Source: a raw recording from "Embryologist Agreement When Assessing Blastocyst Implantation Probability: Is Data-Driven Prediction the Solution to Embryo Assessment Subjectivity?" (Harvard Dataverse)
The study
Embryologists and a data-driven model graded time-lapse videos of human IVF embryos for implantation probability, to examine agreement between assessors; three embryologists also gave morphology scores. This embryo's grades and outcome are not given here. There are no treatment or control groups.

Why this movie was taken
It is one recording of many, collected as material for grading and not chosen for any particular event; it may be uneventful. It shows one living human embryo in a round culture microwell of a time-lapse incubator (EmbryoScope-type, inferred). Grey is label-free transmitted light at one focal plane, with no fluorescent marker; the large bright ring is the well wall. There are 477 frames, about 15.1 min apart (slightly uneven), from 0.4 h to 119.9 h on the instrument's clock; frame 100 = 25.3 h, 200 = 50.4 h, 300 = 75.6 h, 400 = 100.7 h. Clock zero is probably insemination (inferred). No stimulus or treatment is recorded; insemination method, culture conditions and pixel size are unknown. A later stretch without the embryo in view was cut. The film comes from a compressed MP4, reduced to 360 px, with corner labels blanked, one fixed contrast and no registration. Abrupt whole-field changes of position, focus or brightness are probably from the instrument or dish handling.

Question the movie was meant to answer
How does this embryo's appearance change over the recording, what events can be seen, and when?

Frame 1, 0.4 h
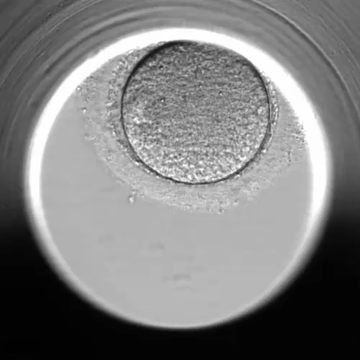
The system is a single human egg at the very start of development, probably minutes after insemination. Its one large cell holds the maternal mRNAs, proteins and mitochondria that must power the first divisions, because the human embryo's own genome is known to take over mainly around the four- to eight-cell stage. Around it lies the zona pellucida, a glycoprotein coat that binds sperm, helps limit polyspermy after activation and later holds the blastomeres together. Normally the sperm triggers calcium oscillations, the egg finishes meiosis II and extrudes a second polar body, and two pronuclei form and break down before first cleavage at roughly a day. Cleavage, compaction and blastocyst formation would follow over five days. The recording tests whether, and when, this embryo reaches those steps.

At present the egg is undivided, with a smooth, round boundary and finely granular cytoplasm. It nearly fills the zona, seen as a paler, rough-textured band, so little perivitelline space has opened. I cannot identify pronuclei, as expected this early, or a polar body, which may lie outside this focal plane. No cumulus mass surrounds the zona, so the egg was probably stripped for ICSI. Fertilization itself cannot yet be judged.

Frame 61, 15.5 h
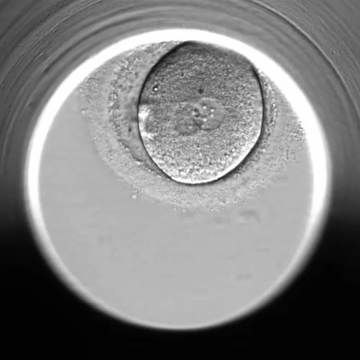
The egg has been activated and is now a zygote, very probably fertilized: it holds two touching pronuclei near its centre. They are only hinted at by 10.4 h, but their outlines are clear by 13.0 h and sharper at 15.5 h. Each is probably one parental genome in a newly built nuclear envelope, although the images cannot show which is maternal or exclude a third out of focus. In other human zygotes, a sperm-derived microtubule aster helps bring pronuclei together. The small round bodies inside the larger-looking pronucleus are probably nucleolar precursors, lying mostly toward its neighbour; the other pronucleus is blurrier, so their sizes are hard to compare.

Meanwhile the cell has drawn in, mainly across its width and mostly before 7.9 h, opening perivitelline space on one side. Blurred bright-and-dark structure at that margin could be a polar body out of focus, but I cannot confirm its extrusion. No cleavage has begun, and the persisting envelopes place the zygote before mitosis.

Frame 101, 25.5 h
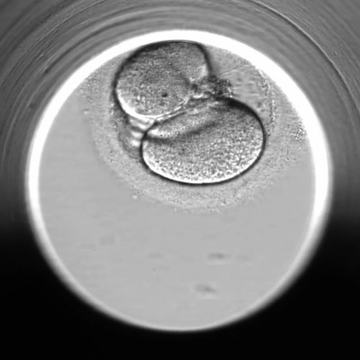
The zygote has entered its first mitosis and divided into two blastomeres. Both pronuclei stay side by side through 21.3 h, with no third seen, which strengthens the case for normal fertilization. By 21.8 h their envelopes are gone, probably because rising CDK1–cyclin B activity disassembled the lamina and freed the chromosomes for the spindle. The cell then broadens, and by 22.8–23.0 h its outline is dented on one side; this relaxes into a rounder shape by 23.5 h, so it was probably a passing cortical contraction. The real furrow cuts in from one side at 23.8 h, and two separate cells are present by 24.1 h. Cleavage therefore takes about 15 minutes to half an hour, presumably through an actomyosin ring that is invisible here, a little over two hours after the envelopes broke down.

The blastomeres then roll against each other, and overlap prevents a volume comparison. From 24.6 h a cluster of small bodies appears at one end of the cleft, probably cytoplasmic fragments shed during division. The bright structure stays at the other margin, still compatible with an out-of-focus polar body. I cannot make out nuclei in the daughters, so their re-formation is unconfirmed.

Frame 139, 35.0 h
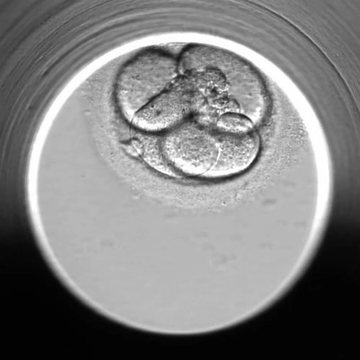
The embryo has completed its second round of cleavage, one blastomere shortly after the other, after nearly ten hours at the two-cell stage. The lower blastomere furrows first, at 33.8 h, giving a brief three-cell embryo at 34.0 h; the upper one has divided by 34.3 h, leaving four main cells. The second division follows the first by only about 15–30 minutes, so the two sisters were running almost in step, using stored cytoplasm without growth between divisions. The four cells then slide into an overlapping group by 35.0 h.

In the long interphase before this, the cells shifted by 27.0 h and then pressed together along a broader contact by 28.8 h. They probably replicated DNA then; a faint round area in the lower blastomere around 29.5–31.5 h is a plausible nucleus, but none is sharply resolved.

Small bodies at the centre, with a larger oval one beside them at 35.0 h, suggest more fragmentation, although the oval body could be a small blastomere. At 33.5 h the bright marginal structure resolves into small rounded bodies, strengthening the polar-body reading, though fragments look similar.

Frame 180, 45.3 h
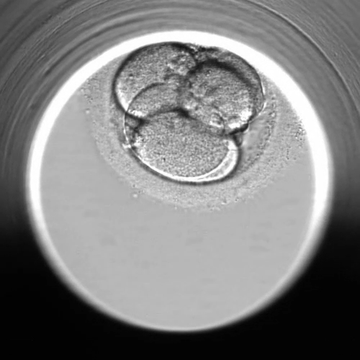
The embryo spends about seven hours in a quiet interphase with four main blastomeres, then starts its third round of mitosis. By 36.8 h the crowded post-division cells have settled into rounded, overlapping blastomeres, and they hold that arrangement through 43.6 h. They are probably replicating DNA and, as known from other human embryos, nearing major genome activation. Faint round areas in one upper blastomere and the lower central region around 38.6–41.8 h are plausible nuclei.

From 44.3 h the cytoplasm in the lower central region looks uniform, as expected if the nuclear envelope has broken down. The upper right blastomere lengthens at 44.8 h, and by 45.1 h a smaller round cell lies in front of a second contour in the same place, so it has very probably divided, the first of the four to do so. By 45.3 h the lower cell has stretched into a broad oval, which fits spindle elongation before its own furrow; no furrow is visible in it yet.

The oval body seen at 35.0 h is no longer distinct by 36.8 h, which weakens the small-blastomere reading; it may have been resorbed or hidden. Small fragments persist between the cells.

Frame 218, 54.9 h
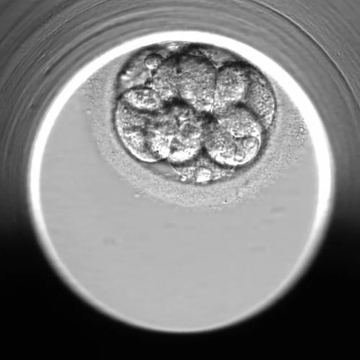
The embryo completes its third round of cleavage within about an hour and becomes an embryo of about eight cells. The lower blastomere is cleft in two by 45.5 h, its left-hand neighbour has divided by 45.8 h, and the upper left blastomere by 46.1 h, following the upper right one, which had probably already divided at 45.1 h. All four lineages therefore enter mitosis almost together, still drawing on a shared maternal programme, although overlap leaves the count open by a cell or two.

From 46.8 h the daughters settle. A boundary becomes visible across the large upper region from 48.6 h and sharpens only gradually until 51.6 h. The divisions here take a frame or two, so such a slow change more probably means a neighbour sliding across than a late division. From 51.6 h the arrangement changes little, consistent with a new interphase. The cells now fill space that was open beside them, but their rounded, distinct outlines show no compaction yet; in human embryos that needs stronger adhesion and actomyosin tension.

A thin, smooth contour beneath the lower cells is probably the edge of a deeper blastomere, and small bright bodies gather over it from 48.1 h. Another rounded body appears among the upper cells. These are probably fragments shed or displaced during division.

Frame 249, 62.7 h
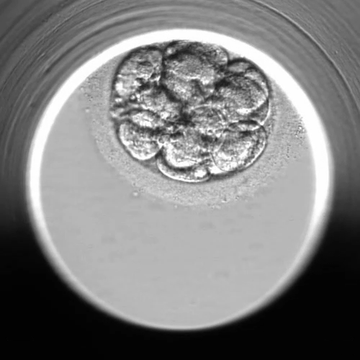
The embryo is entering its fourth round of cleavage, spread over several hours rather than in one synchronous step. Through 58.4 h the cells hold their places, consistent with interphase and DNA replication. The first change comes at 58.9 h, when the large outer cell on the right pulls in and rounds up; by 60.1 h new contours replace the large cells on that side, and by 61.4 h several smaller cells lie there and in the centre. A lower cell drops outward and is partly split by 61.2–61.4 h. The opposite side changes mainly at 62.4–62.7 h, when a distinct cell occupies the region that had looked pale and open. This staggered spread probably reflects blastomeres reaching mitosis at different times, in contrast to the near-synchrony of the round before, though sliding cells contribute and overlap prevents a count; more than eight cells seems likely.

The cells now fill most of the zona, but their scalloped outlines and clear clefts show no compaction. The smooth contour around the lower material stands out as a cell of its own after 61.2 h, which supports a deeper blastomere with bright bodies lying over it. Small bodies remain at the margin.

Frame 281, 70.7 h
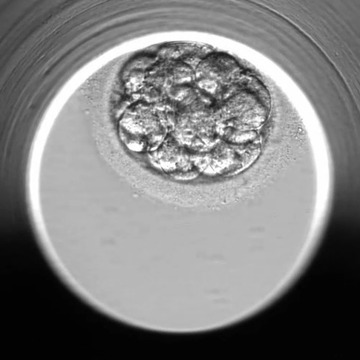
The embryo finishes much of its fourth cleavage round, spends several hours in a calmer phase with tighter cell contacts, then partly rounds up again. Between 62.7 and 63.9 h the layout changes sharply and cells in the lower half become rounder. New boundaries split that region by 65.4 h, so some blastomeres probably divided late, although sliding and overlap still prevent a count.

From 65.4 to 69.4 h the cells mostly hold their places, consistent with interphase. Some neighbours meet along thin, straight contacts, including a three-way junction in the lower part at 66.7 h. This suggests that E-cadherin adhesion and cortical tension are beginning to draw cells together, but crowding inside the zona could also flatten them.

By 70.7 h several cells, notably on the left and at the upper right, bulge with rounder outlines. Mitotic rounding at the start of another cleavage round could loosen contacts this way. Compaction is therefore not established, and small fragments persist at the margin.

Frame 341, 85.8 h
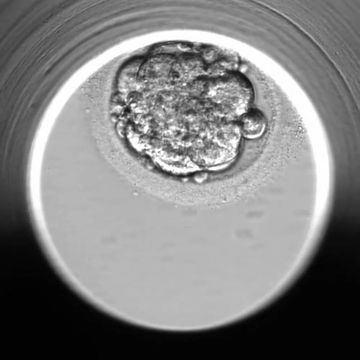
The embryo completes more divisions and then compacts into a morula. At 73.2 h its cells still bulge separately; within the next half hour the large right-hand cell gives way to smaller ones, and by 75.7 h small rounded cells crowd the margin, supporting the earlier mitotic-rounding reading. Between 76.5 and 78.2 h the outer clefts become shallow and the mass draws away from the zona, opening a gap above it. In other mammalian embryos, E-cadherin adhesion and cortical actomyosin tension flatten blastomeres together this way, with outer cells polarizing and building tighter junctions; human embryos are known to compact between days 3 and 4 [PMC8514238], and this timing fits.

Compaction is not a smooth march. The mass is tightest at about 78–81 h; by 82.3 h upper cells spread back toward the zona, and smaller lobes reappear below at 83.2 h, perhaps from further divisions. A sharply bounded sphere in the upper gap at 80.5–81.3 h comes to lie within the embryo's outline as those cells spread, and fades by 84.5 h; it may be a fragment taken up or merely covered.

A small lobe on one flank, visible from about 80.5 h, bulges out at 85.0 h and stands as a round body by 85.8 h. It is probably an outer cell rounding up or being squeezed out rather than one that never joined. Small bodies remain outside. No blastocoel is visible yet.

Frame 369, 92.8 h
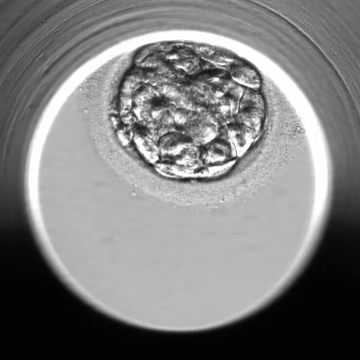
The morula reshapes its surface into a continuous epithelium-like layer and is probably starting to cavitate. First it loosens: from 87.0 h a second rounded lobe bulges out above the round body on the same flank, and by 88.0 h a deep cleft crosses the mass, perhaps because outer cells round up for mitosis. The round body meanwhile flattens against its neighbours and is no longer separate by 88.5–89.0 h, so it was probably a cell drawn back into the layer, though it could have slipped behind it. The upper lobe stays round for about half an hour longer. Smaller cell outlines at 89.3 h fit recent divisions, though relaxing contacts could also reveal them.

From 90.5 h the outer cells flatten against their neighbours, and by 92.8 h the outline is almost smooth, with thin, straight junctions and crescent-shaped marginal profiles. These are probably early trophectoderm cells. In other mammalian embryos, such cells seal tight junctions and pump sodium inward, drawing water between cells. Bright and dark pockets inside could be the first fluid spaces, but no single blastocoel is clear. The mass now occupies most of the former gap beside the zona. Small fragments remain outside.

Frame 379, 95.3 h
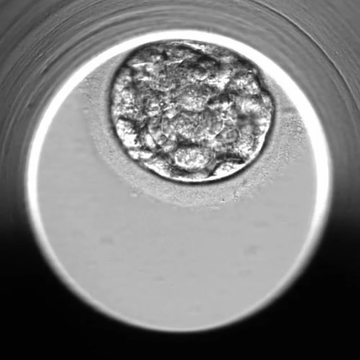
The embryo is now swelling to fill its zona, which strengthens the case that cavitation has begun. Its profile widens by roughly a tenth, with little change in the other direction, and the outline becomes rounder and nearly continuous by 95.3 h. Because cleavage adds little cell mass, this probably reflects fluid entering between cells as outer cells pump sodium and seal their junctions; flattening of the mass could also contribute. No single blastocoel is visible: cells still crowd the centre, so fluid is probably in small, scattered pockets that have yet to merge.

The surface is still being remodelled. A rounded cell bulges at one side by 94.5 h, with a cleft above it, and is largely drawn back into the contour by 95.3 h; it may have rounded for mitosis or been pushed outward. Thin, crescent-shaped cells persist along the lower margin, supporting early trophectoderm identity. The small fragments at the opposite margin fade after 94.5 h, probably squeezed against the zona or hidden. The zona itself is barely stretched.

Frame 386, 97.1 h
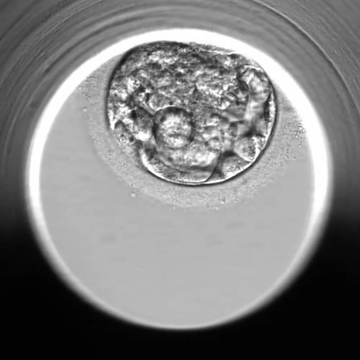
The embryo is now visibly cavitating, and it makes a first small contraction as it does so. Between 95.3 and 95.5 h its width drops abruptly by about 5%, the surface draws off the zona on the left, and small bodies that had been pressed against the zona are exposed again. It has largely filled out by 96.1–96.3 h. Weak contractions of this kind are described in blastocysts, with no settled mechanism [PMC10546075]; a short leak from the first fluid spaces or a squeeze of the outer layer could each explain it.

Fluid spaces then open. At 95.5–95.8 h rounded cells still crowd the interior; by 96.3 h a smooth, pale pocket lies just inside the outer layer on the right, and it lengthens along that layer by 97.1 h, while clearer gaps also appear in the lower part, though the pockets have not clearly merged. Sodium pumping and aquaporins probably drive the water in, and pressure could be cracking contacts apart. The embryo ends only a few percent wider than before the contraction, so part of this is redistribution of space and cells.

Granular cells remain packed in the upper part, but an inner cell mass cannot yet be assigned. One inner cell rounds up steadily from 96.3 h to a sharp sphere at 97.1 h, either preparing for mitosis or losing contacts to fluid. Thin outer cells persist below, while the lower-left margin becomes indented beside the small bodies, perhaps excluded cells or fragments.

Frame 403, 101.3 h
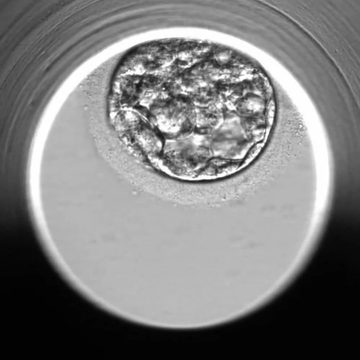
The embryo inflates, abruptly collapses and refills, which is strong evidence that its outer cells enclose pressurised fluid. Clear spaces spread between cells through 99.8 h, especially toward the right, while the embryo stays against the zona. By 100.6 h it has shrunk by roughly a tenth across its width, pulled away from the zona at the lower left, and lost most of its clear spaces. It is nearly back to its former outline by 101.3 h, with a pale cavity again at the lower right. A brief break in trophectoderm junctions, or contraction of the layer, probably let fluid escape; resealing and continued ion pumping would then draw water back.

The collapse also exposes a smooth embryo boundary inside the lower-left bodies, so these are excluded cells or fragments, now pressing an indentation into the refilled embryo. The inner sphere persists, less sharply outlined, without a visible division, which weakens the mitosis reading. An inner cell mass remains unassignable.

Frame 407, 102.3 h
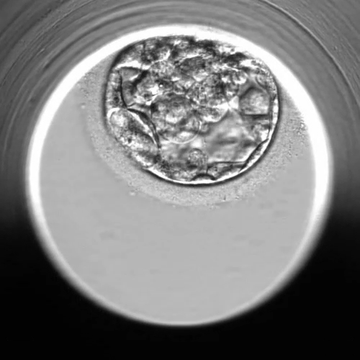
The embryo keeps refilling, and fluid pressure is now stretching its outer layer and separating it from the cells inside. Its outline grows by only about 3–5% over the hour, with no new collapse, so the outer cells have probably resealed and are still pumping ions, with water following. The lower-right cavity broadens, and from 101.8 h a second clear space opens at the upper left, between a thin outer cell and the interior cells. The two spaces are not visibly continuous in this plane.

Cell edges bordering the fluid become taut: a curved boundary along the lower wall straightens by 101.6 h, and the rounded cell on the right becomes angular by 102.3 h. Junctions that still hold while fluid pulls at them would explain this. A small round cell also becomes distinct on the cavity floor. The central sphere now overlaps another rounded contour below it, which could be a neighbour coming into view; I see no furrow. The upper cells remain the most crowded, but the inner cell mass is still undefined.

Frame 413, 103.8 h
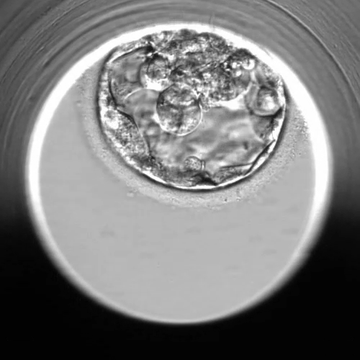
The embryo is now a blastocyst: fluid has opened a broad main cavity and sorted the cells into a thin wall and a granular cluster at the top. The embryo grows about 8–9% across both axes without collapsing, faster than in the previous hour, and the zona beneath it thins, as expected if ion pumping outpaces leakage. Outer cells are stretching into flat trophectoderm. The thick granular bulge at the lower left, which the collapse had shown to lie outside the embryo's smooth boundary, is being pressed flatter between the swelling embryo and the zona; in this plane it is hard to tell excluded cells from the wall that covers them.

From 102.8 h the interior cells pull together and part from the wall, and by 103.6 h their cavity-facing border is smooth. This cluster is the first plausible inner cell mass, though fate cannot be read without markers. A thin curved boundary still spans the upper-left space, probably a stretched cell, so its fluid may not be shared.

The central sphere's overlapping contours become an upright oval at 103.3 h and one sharp sphere by 103.8 h, hanging from the cluster. Lines inside it could be clefts, so I cannot tell one cell from several.

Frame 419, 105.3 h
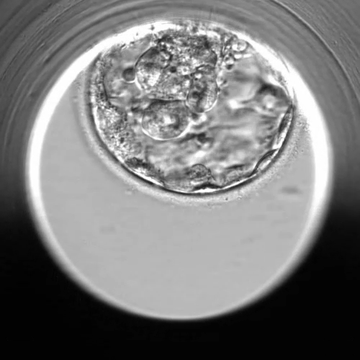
The blastocyst keeps inflating while its interior cells gather into a more compact inner cell mass. Its width grows by roughly another 8% without collapse and the zona thins further, so fluid entry still outpaces leakage. The trophectoderm is stretched into thin, lens-shaped profiles at the lower right, and the small cell on the cavity floor flattens into a low dome.

From 104.6 h the cluster parts from the right-hand wall, and by 105.3 h the cavity reaches up beside it, leaving small bodies in the gap, possibly fragments or remnants of torn contacts. Adhesion and cortical tension among interior cells probably hold them together as pressure peels them off. The boundary across the upper-left space shortens to a thin strand and is barely traceable at 105.3 h, so that space may be joining the main cavity.

At 104.1 h two contours overlap where the hanging sphere was, favouring several cells. One pulls toward the cluster by 104.3 h; a single rounded body remains below, becoming oval by 105.3 h. Rearrangement explains this better than division, though identities are uncertain.

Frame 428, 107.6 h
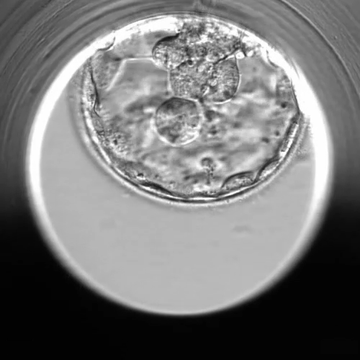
The blastocyst keeps expanding, and its inner cells are peeled further from the wall while thin tethers still link them to it. It grows by roughly 5% without collapse, so ion-driven fluid entry still outpaces leakage; part of the last step, after 107.3 h, may be refocusing. The granular left-hand margin, wall and any excluded cells together, is noticeably thinner.

The inner cell mass narrows into a lobed cluster hanging from the top. A fine line from its lower right side to the wall is clear at 105.8–106.3 h but is lost by 107.3 h, so that contact probably tore, retracted or left focus. A small dark sphere just left of the cluster, probably a fragment, comes free and is gone from view by 106.4 h. On the left, a strand becomes straight and taut by 107.3 h, with an angular wall cell at its end. It could be a stretched contact or a sheet edge, so my suggestion that the upper-left space was joining the main cavity was premature.

The hanging body rounds up by 105.8 h and stays attached. A faint line across it at 107.6 h could be a cell boundary, but no division is evident. The floor cell rounds up and seems to stand clear of the wall from 106.1 h, on a thin stalk by 107.6 h; the plane of focus may be passing above the wall there, so I cannot say that it is losing adhesion.

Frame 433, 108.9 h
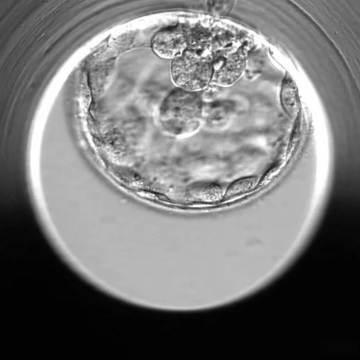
The blastocyst keeps expanding by a few percent without collapse, and something out of focus now shows beyond its upper edge, where the inner cell mass presses toward the well wall. A rounded outline appears there at 107.8 h, breaks into dark streaks at 108.4 h and is rounded again at 108.9 h. A bleb of trophectoderm pushed by cavity pressure through a local opening in the zona, perhaps the ICSI puncture, could swell and shrink like this; squeezed-out fragments, or a distorted view of the embryo through the curved well wall, are also possible. I cannot see an opening, so herniation is only a suggestion.

The inner cell mass draws upward and separates into rounder lobes, with bright small bodies in its clefts from 108.1 h. These could be apoptotic debris or trapped fragments. The hanging body slips partly behind the cluster, and a second, blurred rounded body becomes distinct beside it.

The floor cell sits on the wall by 108.1 h as a low dome, so it had either stayed attached all along or re-spread after a brief rounding; no division was visible. On the left, the taut strand relaxes into a smooth arch, favouring a stretched sheet edge over a simple tether.

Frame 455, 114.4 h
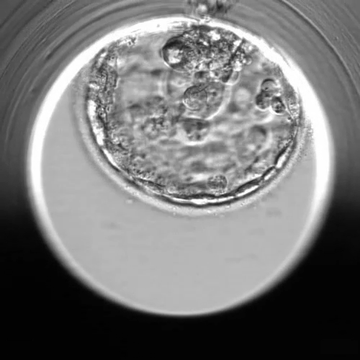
The blastocyst's growth stalls, some of its cells round up or break apart, and then it partly deflates. Its outline is nearly constant through 113.4 h; by 114.4 h it has narrowed by roughly 5%, the left wall is thicker, and the pale zona beside it has thickened again while staying against the embryo. Fluid probably leaked through a strained junction, letting the stretched trophectoderm and the elastic zona recoil together.

About an hour and a half before this, a lens-shaped wall cell on the right, rounded up since 111.6 h, gives way between 112.1 and 112.4 h to three or more small bodies, which protrude inward by 114.4 h. Apoptotic fragmentation fits better than simple division, though overlapping cells are possible.

In the inner cell mass, the bright cleft body grows into a sharply bounded sphere by 111.6 h, is squeezed into an angular shape at 112 h and rounds up again, so it is soft, perhaps a vacuole or engulfed debris. The hanging cell shows a probable nucleus at 111.6 h but no clear division; it narrows by 113.4 h and then drops out of focus. By 114.4 h the cluster is coarse and its lobes are indistinct, from recoil or degeneration. The structure beyond the zona fades after 109.4 h and returns as an irregular clump by 114.1 h, so it has not grown into a hatching bulge.

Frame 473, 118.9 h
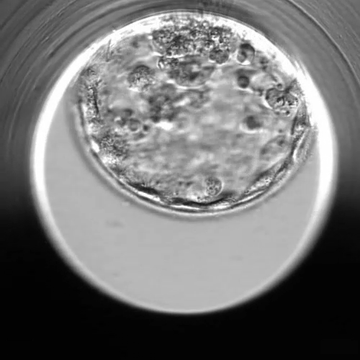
The blastocyst deflates a little further, then reseals and re-expands, so enough trophectoderm remains sealed and pumping ions to rebuild pressure. Its width falls by about another 5% to a minimum near 115.1 h, then recovers and passes the 114.4 h value by 118.1 h. By 118.9 h it is about 7% wider than at the start, and the zona, which thickened as the embryo shrank, is stretched thin again.

Refilling pulls on the inner cells. A cell at the base of the cluster, possibly the former hanging cell, becomes a taut, pointed cup tethered on both sides by 117.4 h and then forms the cluster's cavity border. A clear, bubble-like body swells beside the cluster at 114.9–115.4 h and is gone by 115.6 h; it could be a bleb or vacuole. Rounded bodies keep changing within the cluster, so the sharply bounded sphere can no longer be followed. By 118.9 h the cluster is flatter and coarsely granular, its cells hard to resolve. A straight line also spans the lower-right wall from about 115.4 to 117.9 h, probably the edge of a stretched cell.

Round, dark bodies persist along the right wall, and others appear in the cavity and on the left. Continuing apoptosis is likely, alongside otherwise effective pumping, though detached cells look similar. The floor cell rounds up again without visible division. The clump beyond the zona blurs without growing, so hatching is not supported.

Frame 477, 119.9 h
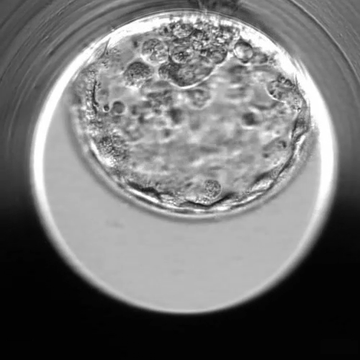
The blastocyst holds its pressure to the end of the recording. Its outline widens by no more than a few percent and does not collapse again, so ion pumping now roughly balances leakage and the elastic resistance of the zona. It remains enclosed, with no clear hatching.

The main change is in the inner cell mass. From 119.4 h rounded cells emerge at its left edge, and by 119.9 h one is a distinct sphere with others beside it, above a smooth, cup-shaped cavity border. Weakened adhesion or mitotic rounding could produce this, as could cells shifting into focus; no division is visible. Intact-looking cells weaken my suggestion that the coarse cluster was degenerating, though viability and fate cannot be read without markers.

A separate granular cell persists nearby, and small bodies shift toward the left wall. Some right-wall bodies change or disappear, possibly through drift or engulfment. Others remain, so ongoing apoptosis is still plausible. The floor cell stays round and undivided.

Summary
A human embryo first divides stored maternal cytoplasm without growing, then binds its cells into a sealed epithelium that pumps itself full of fluid. Here the egg showed two pronuclei clearly by 13.0 h, gone by 21.8 h, and cleaved at 23.8–24.1 h. The two blastomeres divided one after the other, through three cells at 34.0 h to four by 34.3 h, and all four divided again between about 45.1 and 46.1 h, giving about eight cells. The fourth round, from 58.9 h, was spread over several hours. Contacts tightened from 65.4 h, loosened at 70.7 h, and the embryo compacted into a morula at 76.5–78.2 h. After loosening again at 87–88 h, its outer cells flattened by 92.8 h. It contracted slightly at 95.5 h, fluid pockets were visible from 96.3 h, it collapsed between 100.3 and 100.6 h, refilled by 101.3 h, and by 103.8 h was a blastocyst with a plausible inner cell mass. From 95.3 h to the end its width grew by roughly 35–40%, presumably through ion-driven water entry, and the zona thinned. A partial deflation, lowest near 115.1 h, was also reversed. It ended expanded and unhatched.

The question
The movie answers the question partly: the order and timing of the main stages are clear, but later cell numbers and fates are not. Pronuclei (clear 13.0–21.3 h) and the first three cleavages (24.1, 34.0–34.3 and 45.1–46.1 h) are the best-timed early events. The 54.9 h frame shows separate, uncompacted blastomeres, and 95.3 h a nearly continuous surface still crowded inside. By 105.3 h a cavity, thin trophectoderm and inner cluster are evident; 119.9 h shows full expansion within the zona. Overlap in one focal plane makes the eight-cell count approximate and prevents counts after it, and late sizes are also affected by refocusing. Sperm entry and polar-body extrusion were not confirmed, and neither viability nor implantation potential can be judged.

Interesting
1. The embryo shrank by about a tenth across its width within one 15-minute interval by 100.6 h and refilled within about 45 min, after a smaller contraction of about 5% at 95.5 h. Fluid escape is very likely for the larger one; whether junctions broke or the layer contracted first is unknown, and the mechanism of such collapses in human blastocysts is unsettled [PMC10546075]. Fluorescent dextran in the cavity, with live junction and myosin reporters, could separate these.

2. Compaction loosened at 70.7 h and 87–88 h, and a lobe of the morula that had bulged out as a round body at 85.0–85.8 h was no longer separate by 88.5–89.0 h. Mitotic rounding may temporarily weaken contacts, and a cell may be squeezed out and drawn back. I am moderately sure of the loosening, less sure of the return. Three-dimensional nuclear and membrane imaging with lineage tracing would test both.

3. A right-wall cell broke into small bodies between 112.1 and 112.4 h, about an hour and a half before the partial deflation. Apoptosis could have opened a leak, or strain could have triggered death; the link may be coincidental, and my confidence is low. A live caspase reporter with a cavity tracer would show how the two are linked, and similar bodies at 119.9 h could be examined by TUNEL staining in donated embryos.

